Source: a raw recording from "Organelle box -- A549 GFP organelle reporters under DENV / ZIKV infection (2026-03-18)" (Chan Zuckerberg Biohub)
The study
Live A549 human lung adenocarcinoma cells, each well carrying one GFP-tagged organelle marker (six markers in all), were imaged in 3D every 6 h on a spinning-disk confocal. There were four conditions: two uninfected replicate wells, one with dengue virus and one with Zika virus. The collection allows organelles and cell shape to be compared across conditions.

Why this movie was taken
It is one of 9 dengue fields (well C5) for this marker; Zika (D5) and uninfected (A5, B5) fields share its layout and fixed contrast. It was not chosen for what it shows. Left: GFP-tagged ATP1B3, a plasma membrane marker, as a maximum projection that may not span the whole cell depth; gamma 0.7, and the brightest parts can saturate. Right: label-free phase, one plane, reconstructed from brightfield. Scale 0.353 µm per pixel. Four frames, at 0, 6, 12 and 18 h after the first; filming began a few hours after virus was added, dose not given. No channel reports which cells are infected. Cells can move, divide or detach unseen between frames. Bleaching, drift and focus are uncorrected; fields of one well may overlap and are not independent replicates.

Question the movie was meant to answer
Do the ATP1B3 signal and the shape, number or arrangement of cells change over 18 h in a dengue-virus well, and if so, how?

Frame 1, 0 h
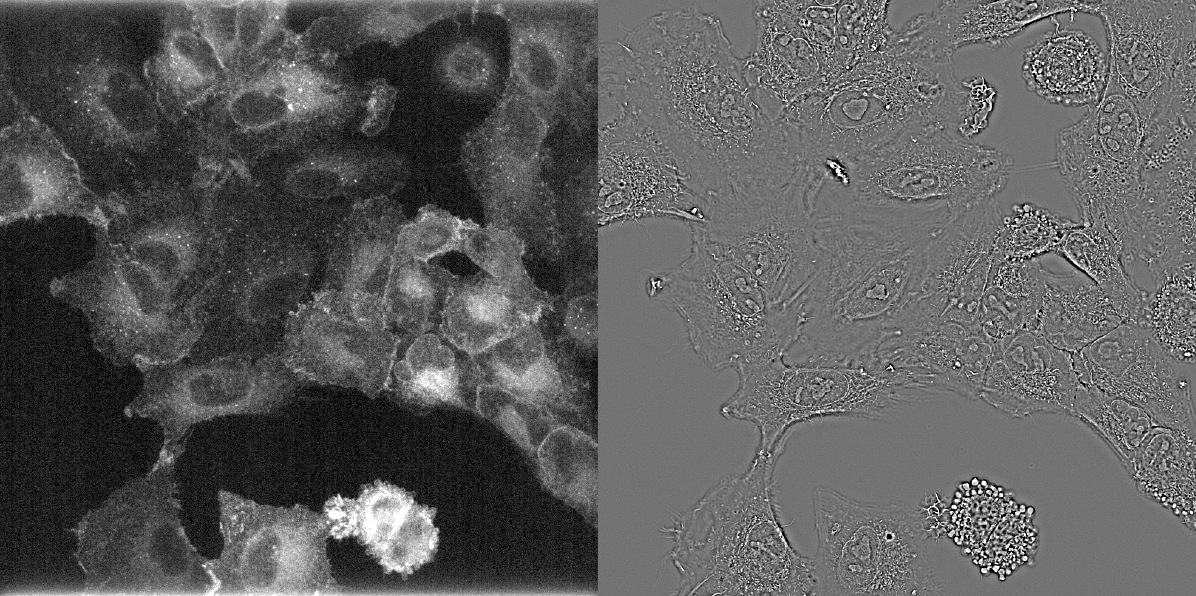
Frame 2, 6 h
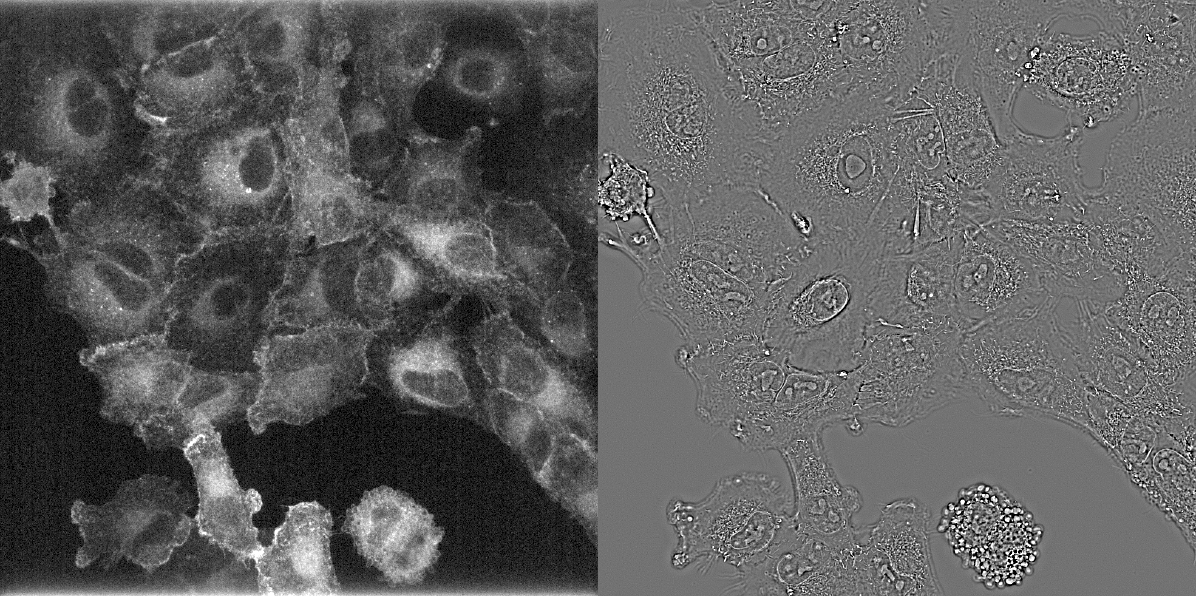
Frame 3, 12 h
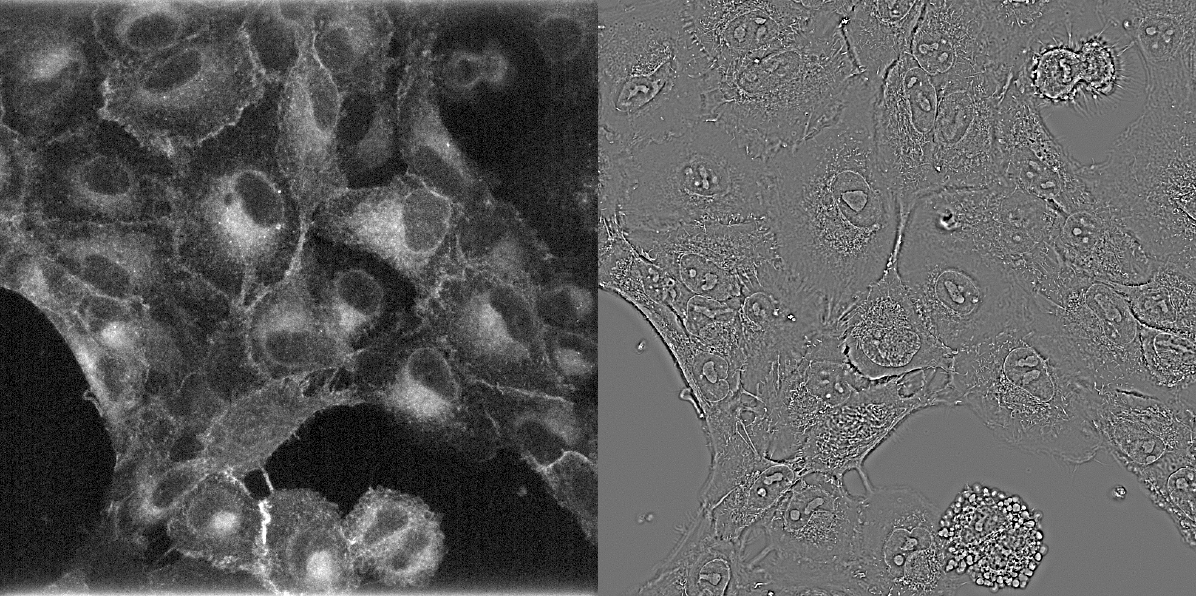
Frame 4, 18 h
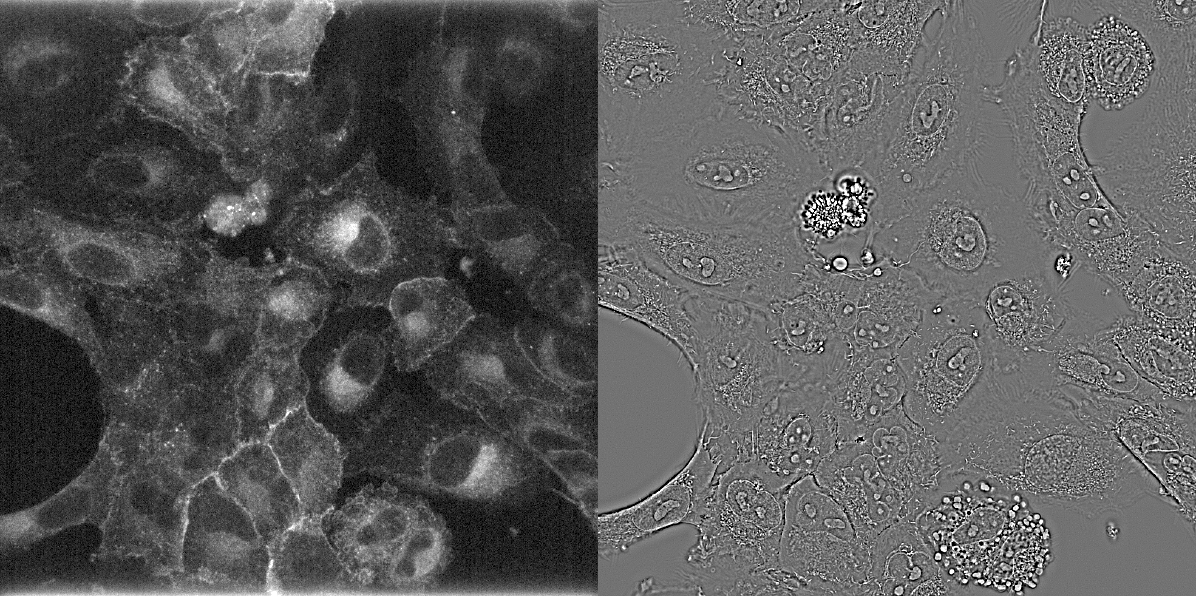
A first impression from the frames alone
ATP1B3 condenses from a perinuclear haze into compact, one-sided juxtanuclear pools. Frames: at 0 h most internal signal is a broad haze. At 12 and 18 h several cells hold a smooth, dense wedge on one side of the nucleus. Earlier counts in the notes put such spots at about three rising to twelve here, similar in another dengue field, and three to six in uninfected fields at the end. Knowledge: flaviviruses gather ER membrane into perinuclear replication compartments, and β subunits fold and assemble in the ER. Inference: a plasma membrane marker may report remodelled or congested secretory membranes. A compacted Golgi or recycling endosome would look the same, and infected cells are unmarked.

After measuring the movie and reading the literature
Cell-surface pump marker pools beside nuclei, dengue well
In two fields of one dengue-virus well, compact one-sided pools of a tagged cell-surface pump protein beside the nucleus were scored in 19 of 47 lung cells at 18 h, against 2 of 43 at the start and 5 of 73 uninfected cells at 18 h; what the pools are, and whether virus causes them, is untested.

No test here can show which cells are infected or what membrane the pools are: there is no viral, ER or Golgi label, and one dengue well. One of my two measurements was null for Zika.

ATP1B3 is a β subunit of the sodium pump and folds in the ER (established knowledge), so some signal inside the cell is expected. In this field part of it appears as dense, smooth, one-sided masses beside the nucleus at 12 and 18 h, where haze is commoner at 0 h. Granular bodies lie at matching places in phase, and some nuclei are concave there; I did not count these or compare them with controls. Cells were not tracked, so the change is shown in the population only.

I scored 48 shuffled tiles from six fields, having already seen most of them. Compact pools were in 2 of 43 dengue-well cells and 3 of 54 uninfected cells at 0 h. At 18 h they were in 19 of 47 dengue-well cells (8/25, 11/22), 10 of 29 in one Zika field and 5 of 73 uninfected cells (0/25, 4/26, 1/22). Half-height area at hand-picked nuclei agreed for dengue (120 vs 159 µm², p=0.0012; six settings p=0.0003-0.012) but not for Zika (p=0.94). Contrast, sharpness and peak did not differ for dengue. Two automatic detectors found no difference (compact peaks 29/62 dengue, 35/84 uninfected); the second also marks junctions and haze. These p values describe cells, not independent infections.

The best explanation, about 60%, is a flavivirus viroplasm: ER gathered beside the nucleus, carrying ATP1B3. The nearest paper I opened, PMC8699624, shows it for Zika and dengue serotype 2 in fixed cells, though dengue matured at 48 h, later than here. PMC13288479 shows one-sided clusters in A549 for Zika and West Nile. Compacted Golgi or recycling endosome is about 20%. Well, density or cell-height differences are about 15%: a maximum projection can brighten thick cytoplasm beside the nucleus, and it may not span the cell. Projection applies equally to controls, but cell height was not measured. Four frames 6 h apart also hide how pools form.

The record reports no results. What is left as new is narrow: an ATP1B3 reporter showing such pools in live cells. Whether the pump is held back from the surface was not measured. The deciding test is ATP1B3-GFP cells stained for NS protein or dsRNA with ER and Golgi markers, in several wells; equal pool frequency in NS-negative and NS-positive cells would refute it.

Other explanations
1. Compacted Golgi, TGN or recycling endosome, about 20%. For: juxtanuclear and one-sided; the Golgi MTOC is closely associated with the ZIKV viroplasm. Against: pools look large and smooth (about 120 µm² at half height). No Golgi or endosome label in these cells; mixtures possible.
2. Ordinary well, density, spreading or cell-height differences, including the projection, about 15%. For: one well per virus; 4/26 pool cells in one control; a maximum projection that may not span the depth can brighten a thick region beside the nucleus, and a single-plane phase body does not exclude this. Against: 0 h scores alike (2/43 vs 3/54); the most crowded field is a control (0.90 cover). Density and spreading were not matched cell by cell, and height was not measured.
3. Aggresome of misfolded tagged protein apart from ER, about 3%. WNV and ZIKV induce aggresome-like clusters with modified ER in A549, so it overlaps with the main explanation.
4. Saturation, display, focus or bleaching alone, about 2%. Against: fixed contrast, 0.04% saturation. Focus and bleaching were not measured.

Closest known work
Nearest: PMC8699624 (opened passages). ZIKV gathers ER into one compartment beside a concave nucleus (mature in 23% of infected cells at 12 h, 79% at 24 h); DENV-2 forms similar ones, mature at 48 h. Same: form, one-sidedness, rise with time. Differs: fixed cells with ER and viral markers; no Na,K-ATPase in the passages opened. Left as new: only that an ATP1B3 reporter shows such pools in live cells of a dengue well.
PMC13288479 (opened passages): WNV and ZIKV replication vesicles cluster on one side of the nucleus in A549, with calnexin for WNV (ZIKV about 80% at 24 h). Same cell line; no dengue data or ATP1B3 in the passages opened.
PMC10754076 (opened passages): live imaging of ER concentrating into perinuclear compartments with ZIKV in HeLa; DENV in the supplement.
PMC7708840 (abstract only): ZIKV dense central ER.
PMC7363852 (abstract only): Na,K-ATPase inhibitors block ZIKV replication.
PMC7073107 (abstract only): Na,K-ATPase β retained in ER under high CO2, no virus.

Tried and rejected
Automatic blob count and peak/half-height detector did not separate conditions. The overlay shows the second also marks junctions, debris and broad haze; it does find clear pools but is not specific, so its null neither supports nor excludes the finding. The first was not checked against visible pools. Contrast, sharpness and peak were null for DENV. Correlation of GFP with phase granularity was 0.25-0.63 and similar across conditions, so the phase match does not separate conditions at field level. The first reader's counts (three to twelve) were not reproduced; I scored 2 then 8 in the main movie. Phase panels of DENV_3, U1_2 and ZIKV_7 were viewed but not scored.

